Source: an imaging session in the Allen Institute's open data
# A repeated picture lowers the activity of upper-layer inhibitory cells more than it raises it

Inhibitory neurons in the visual cortex are usually expected to follow excitation: a picture appears, the cortex fires, and inhibition rises to match. In this mouse, viewing a repeated picture, that held for less than half a second. After a brief rise, the calcium signal of the inhibitory population fell for about two seconds below where it would have been without the picture. Over that time, cells lowered by a flash outnumbered cells raised by it three to one. Two fifths of the cells climbed when the screen stayed blank, and the population's standing level depended on which picture was repeating.

The session was the one in which the protocol replaces the training pictures with a new set. Yet only a small group of cells surged when the pictures began, and the surge faded within about six minutes.

## The cells and the task

Cortical inhibitory cells fall into a few families. Parvalbumin cells give fast inhibition near the cell body, somatostatin cells inhibit dendrites and other inhibitory cells, and VIP cells mainly inhibit somatostatin cells. A fourth family, which includes neurogliaform cells, dominates layer 1. Here the calcium indicator jGCaMP8s was expressed in inhibitory cells of all families, so they can be compared side by side, but no cell's family is known.

The recording covers 501 active cells in primary visual cortex of a five-month-old female mouse. They lay in eight planes, each 400 µm wide, from 32 to 296 µm deep, which spans roughly layer 1 and layers 2/3. Activity is given in points, meaning percentage points of fluorescence change (ΔF/F).

For an hour, one of eight natural pictures flashed for 250 ms every 750 ms, with blank grey between flashes. The mouse earned water by licking when the picture changed. There were 258 changes, and 182 flashes were left out at random. Five minutes of blank screen came before and after the task, and a film closed the session. The mouse caught 98 of 169 changes in the first 45 minutes, while licking at 12% of unchanged flashes. It then gave up and caught 1 of 84. It mostly shuffled on its wheel, at a median of about 1 cm/s.

## One flash gives a short rise and a long fall

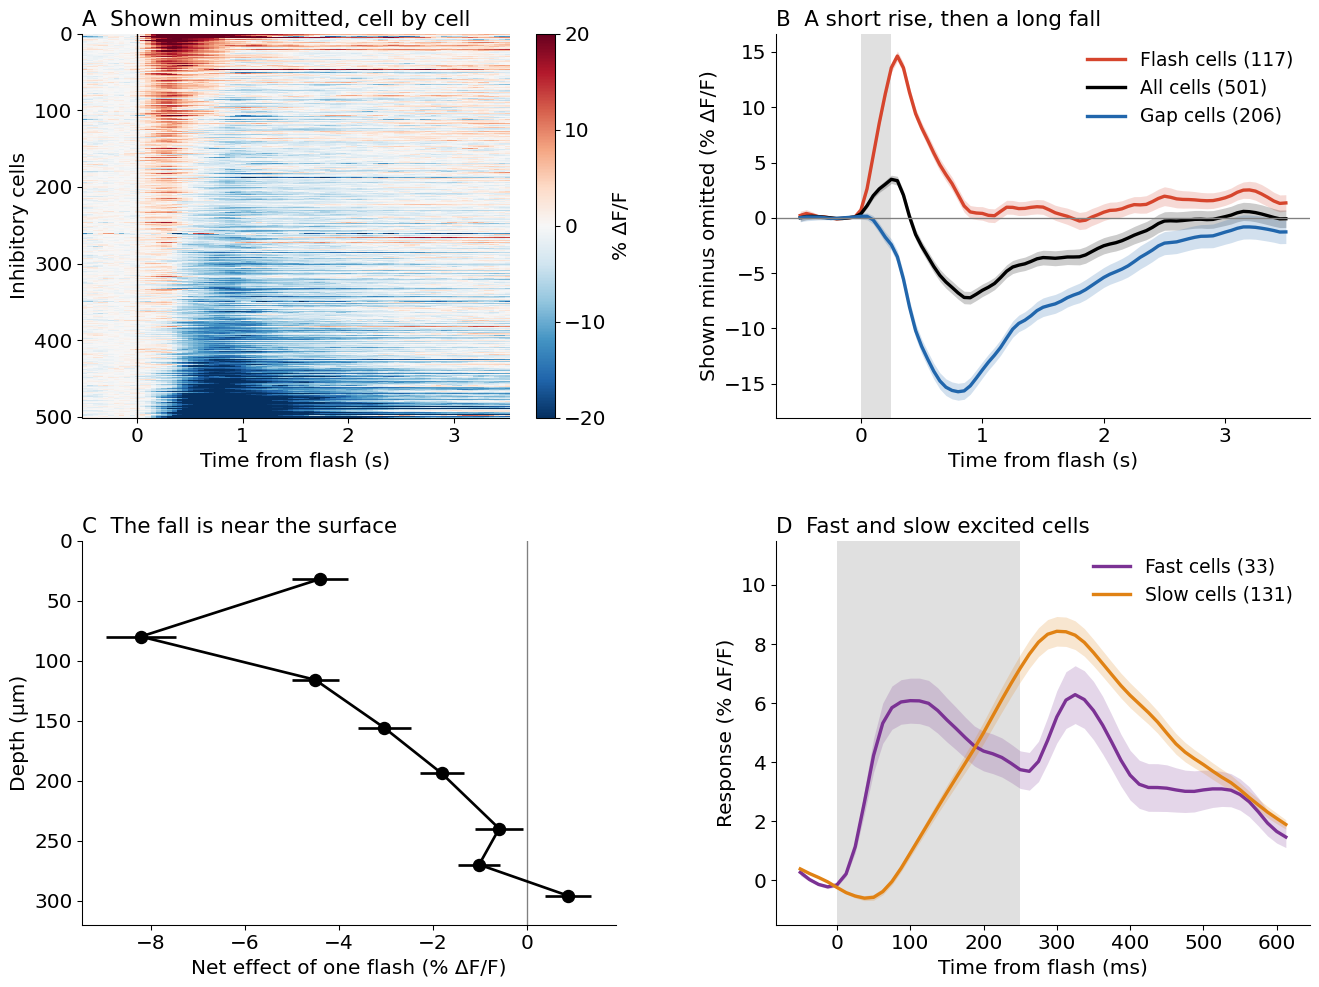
In all figures, grey bars mark pictures on the screen, and bands and error bars are standard errors. In this one, only the flash under study is marked, although the usual flashes followed it.

Compared with the moment just before it, a flash raised the signal in 90% of cells. That comparison misleads, because many cells are already climbing when the flash arrives. The random omissions show what the cells would have done without it, although any active response to the omission then counts as a fall.

Against that standard, a repeated flash raised the population by 3.5 points at 0.25 s. The effect reversed by 0.45 s, reached −7.2 points at 0.9 s and was gone by about 2.5 s (panels A and B). Over the first 0.75 s, rise and fall about cancelled, with 186 cells reliably lowered and 178 reliably raised. Over 2.25 s the net effect was −3.0 ± 0.5 points, with 242 cells lowered and 75 raised.

This imbalance belonged to repeats. A changed picture gave a larger rise, of about 9 points, and its net effect over 2.25 s was close to zero (−0.7 ± 0.7), with nearly as many cells raised as lowered.

For repeats, the balance depended on depth (panel C). The net effect was −5.7 points in the top three planes and strongest at 80 µm, where it reached −8.2. At 240 µm and deeper it was on average indistinguishable from zero.

The fall was as large when the mouse was nearly still (−2.9), and it persisted after the mouse stopped working. It also survived full subtraction of the glow from surrounding axons and dendrites (−2.5). The brief rise was less secure: the same subtraction more than halved it, so part of it may belong to those fibres.

The probable cause is inhibition between inhibitory cells, with a driven minority suppressing a larger, spontaneously active group above it. A withdrawal of excitatory input would look the same. Firing inferred from the calcium signal had recovered by about 1 s, so the long tail of the fall probably reflects how slowly calcium clears.

## Gap cells climb towards their blank-screen level

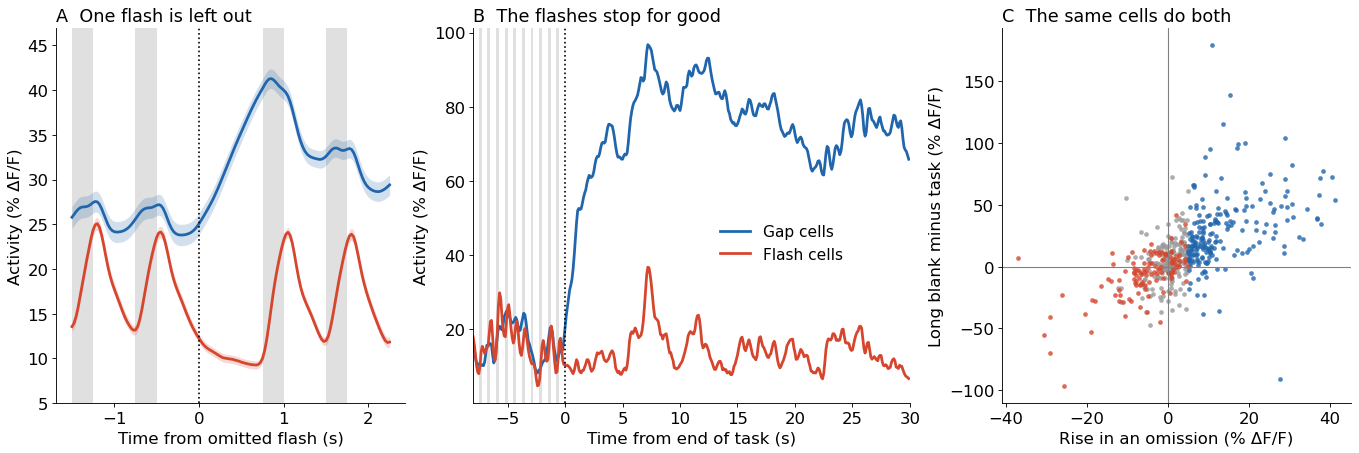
When a flash was left out, 206 cells (41%) rose reliably and by more than 5 points. These "gap cells" climbed by 14 points on average, until the next picture turned them back (panel A). They made up 54% of cells in the top three planes and 28% in the bottom three. Another 117 "flash cells" rose by more than 5 points to the average flash and mostly sank during omissions. They showed the opposite gradient, from 16% to 38%. The two groups are the ends of a continuum.

A rise at an omission could signal a broken expectation. The end of the task suggests something simpler. When the flashes stopped for good, gap cells began the same climb and kept going (panel B). They overshot and then stayed high through the five-minute blank, averaging 57 points against 28 in the last minutes of the task. Running did not explain this, since the levels were 52 and 26 when the mouse was nearly still. The closing film pushed these cells down by 39 points and lifted flash cells by 16.

Across all cells, the rise in a single omission predicted the rise in the long blank (r = 0.62, panel C). It also predicted which cells preferred the blank before the task (r = 0.55), when no rhythm had yet been shown that day, although the mouse moved more then.

The omission response here therefore looks mostly like release from suppression by the pictures. This agrees with electrical recordings in the same task, where visual cortical firing ramps through an omission without a break at the expected time (Nitzan and Buzsáki, 2025, PMC12094227). VIP cells are known to ramp during omissions (Garrett and colleagues, 2020, PMC7043888) and to be suppressed by high contrast (Millman and colleagues, 2020, PMC7591255). Many gap cells are probably VIP cells. But they included 48% of the cells at 32 µm, so other layer 1 types probably behave this way too.

## Excited cells respond in a fixed order

Among 186 clearly excited cells outside the gap group, the order of response was highly repeatable (r = 0.94 between halves of the trials). A fast set of 33 cells reached half of its peak about 45 ms after the picture appeared. A slow set of 131 took about 190 ms (first figure, panel D), and the rest lay between. The absolute times are uncertain by a few tens of milliseconds, but the lag between the sets does not depend on that.

Fast cells marked both ends of the flash. They peaked near 100 ms and sagged while the picture stayed on, and 25 of the 33 rose again when it went off. Slow cells built steadily until just after the picture ended. Fast cells were concentrated at depth: 79% lay at 240 µm or below, against 48% of slow cells.

A reasonable guess is that the fast cells are parvalbumin cells driven by input ascending from layer 4. The slow cells may include somatostatin cells, whose excitatory inputs are known to strengthen during sustained firing. Gap cells began to fall at about 100 ms, just as the fast cells peaked and the slow cells rose. That timing fits either set being the source of the suppression, and does not prove a connection.

## Each picture sets a standing level of activity

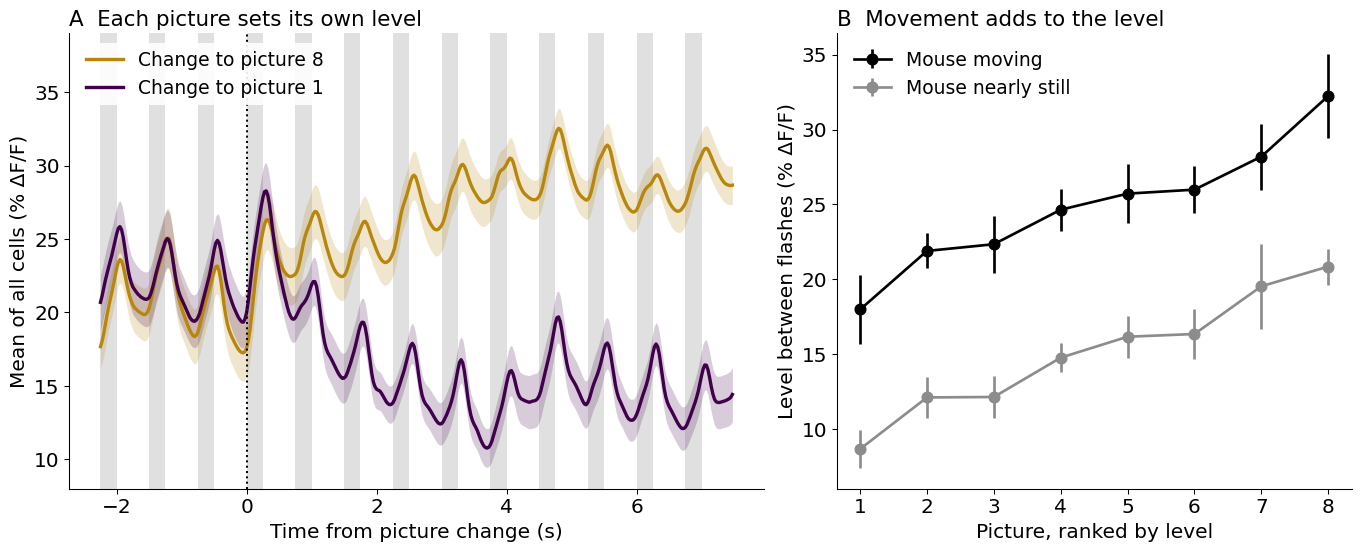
The pictures were matched in mean luminance, yet they held the population at different levels, even in the blank between flashes. Ranked from picture 1 to picture 8, the level ran from 14 to 27 points. That span is more than three times the average bump of 3.8 points on a repeated flash.

The level depended on the picture in 481 of the 501 cells. In the median cell, the picture explained 28% of the variation left after allowing for running, licking and time, against 2% by chance. The cells partly agreed with one another, gap cells much more than flash cells. Picture 8 gave the highest level in 226 cells and picture 1 the lowest in 181, where an even spread would give about 63. Close neighbours were scarcely more alike in their preferences than cells over 300 µm apart (correlations of 0.29 and 0.27).

Movement raised the level by about 10 points under every picture and preserved the ranking (panel B). Locomotion is known to raise activity in the main inhibitory families (Pakan and colleagues, 2016, PMC5030095). Here, exchanging one picture for another could shift these cells as much as moving did. The gap between the extreme pictures remained 11 points after full subtraction of the surrounding glow.

The highest level did not come from the largest response. Picture 8 evoked the smallest bump of all, and gap cells under it still sat below their blank-screen level (39 against 57 points). It may simply be the picture that suppresses least, perhaps because it has little contrast in the part of the visual field this patch sees. That is a guess, and across all eight pictures bump size and level were not reliably related.

The level moved slowly (panel A). After a change, the pattern across cells took about 1.3 s to travel halfway to the new picture's pattern and about 5 s to cover 90%. Activity late in an omission, more than a second after the picture was last seen, still identified that picture on 97% of held-out trials. Firing inferred from the calcium signal switched much sooner, so this persistence may be slowly clearing calcium rather than a memory held in spikes. The firm result is that time-averaged inhibitory activity depends strongly on which picture is repeating.

## A small group surges for the first six minutes

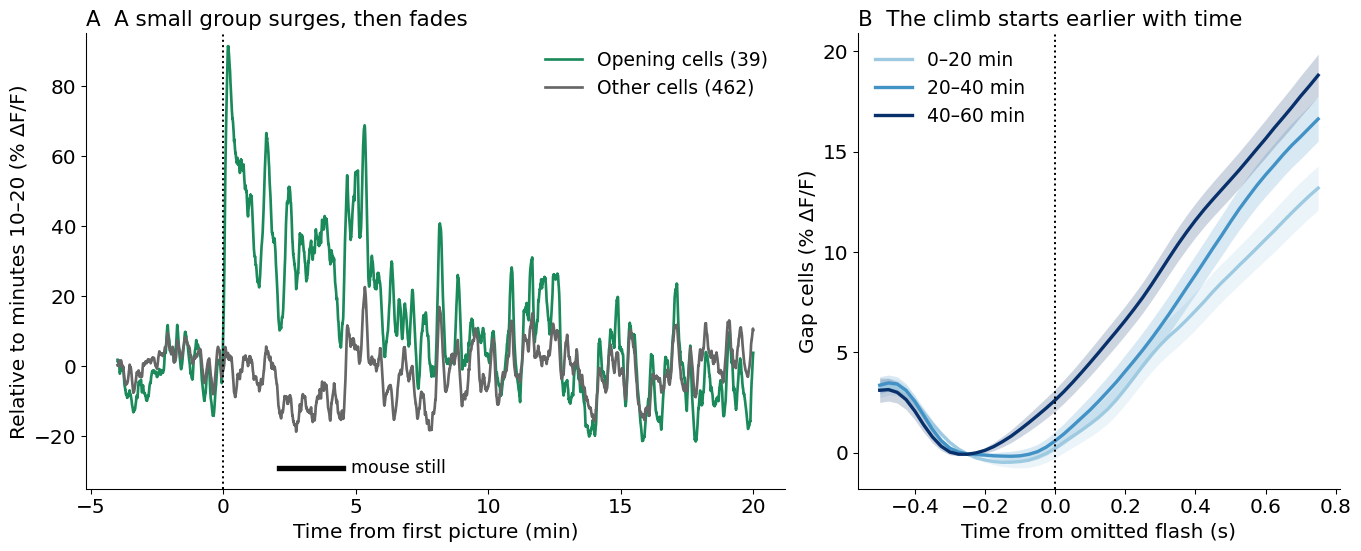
When the pictures began, 39 cells (8%) jumped at least 20 points above both their blank-screen level and their level later in the task. In the first two minutes these "opening cells" stood 51 points above that later level (panel A). The average of the other cells barely moved, as a rise in flash cells offset a fall in gap cells. By minutes six to ten the excess had shrunk to 10 points.

The surge outlasted the movement that accompanied the start. Between about two and four and a half minutes, the mouse sat still, although it kept licking for water. Other cells dropped 11 points below their later level, while opening cells stayed 30 points above theirs. A drift in focus would not produce such an abrupt onset either.

The group is the tail of a continuum, so its exact size is uncertain. At later moments of the task, typically 5 cells met the same criterion, but 30 or more could do so when the mouse began to move more. Those were mostly gap cells. What sets opening cells apart is that they stayed high without movement.

Opening cells were mostly superficial, with 29 of the 39 at 156 µm or above. As a group they did not rise during omissions, although their definition works against including gap cells. Like flash cells, they responded to picture changes more than the rest did, with an extra 9 points against 5. They surged again in the first seconds of the film, by 52 points against 15, though flash cells also rose by 38 and the mouse was then running at its fastest.

VIP cells are known to be driven by novel pictures and suppressed by familiar ones (Garrett and colleagues, 2020). Opening cells could be a subset that receives a novelty signal, perhaps through feedback or neuromodulatory fibres in the upper layers. They could equally respond to the start of any stimulation. A session with familiar pictures would be needed to tell these apart.

## The gap climb is present within minutes and starts earlier over the hour

In that earlier work, ramping by VIP cells was mainly a feature of familiar pictures. Here gap cells already rose by 12 points in the nine omissions of the first five minutes. Ramping and the opening surge thus ran at the same time in largely different cells, and the ramp did not need long experience with these pictures.

The climb did change with time (panel B above). It averaged 11, 14 and 15 points in successive thirds of the hour, and it began earlier. In the first ten minutes, gap cells were flat just before an ordinary flash. In the last ten they were already rising by 1.3 points in the preceding 200 ms.

The focus drifted by about 10 µm in the shallow planes, which dimmed, and by only 3 to 4 µm in the deep planes, which brightened. The growth appeared in both, so drift is an unlikely cause. Behaviour is harder to exclude, because the mouse ran more and stopped working late in the hour. The climb was about 3 points smaller around licks, and allowing for this left its growth in size uncertain. The earlier start was more secure, appearing even when the mouse was nearly still and not licking.

One possibility is that each flash suppresses for a shorter time as the pictures become familiar. Recovery would then start earlier and look like anticipation, without any clock.

## The previous picture matters more than the mouse's choice

Flash cells responded to a changed picture with 21 points and to a repeated one with 12, both measured against an omitted flash. Nearly the whole drop came in one step: the second showing already gave 12, and later ones gave about the same. The size of the change response did not depend detectably on how long the old picture had been repeating. This fits adaptation that is specific to the picture and nearly complete after one exposure, perhaps at the synapses feeding these cells.

A skipped flash undid at most part of this adaptation. After an omission, flash cells started 3 to 4 points lower and so rose further. But they averaged the same 22 points around their peak as on any repeat, against 30 for a real change. The mouse was more easily fooled. It licked at 38% of unchanged pictures that followed an omission, three times its usual rate. The size of the gap cells' climb did not predict those licks.

Nor did a large change response predict success. Averaged over all cells, it was 9.2 points on hits and 10.1 on misses. It fell to 7.6 after the mouse gave up, while the response to repeats held steady. Outcome mattered mainly afterwards. Between about one and two seconds after a hit, the population was 7 points lower than after a miss, or 4 points after allowing for the mouse slowing to drink. The remainder could reflect licking, the reward itself or a change in arousal.

## What this suggests about the circuit

In this patch of cortex, a picture shifts activity between inhibitory populations. Cells concentrated deeper follow each flash, first a fast set and then a slow one. A larger, more superficial group is active on a blank screen and is held down by pictures, by an amount that differs from picture to picture. If that group inhibits dendrites and other inhibitory cells, as its depth suggests, pictures change where inhibition lands as well as how much there is.

This is one session in one mouse, with no measure of excitatory cells or pupil size. Calcium signals also report spikes unequally across cell families and probably understate fast-spiking cells. The net fall after a repeated picture is therefore a fact about the activity of these cells, and does not show that pyramidal neurons receive less inhibition in total.

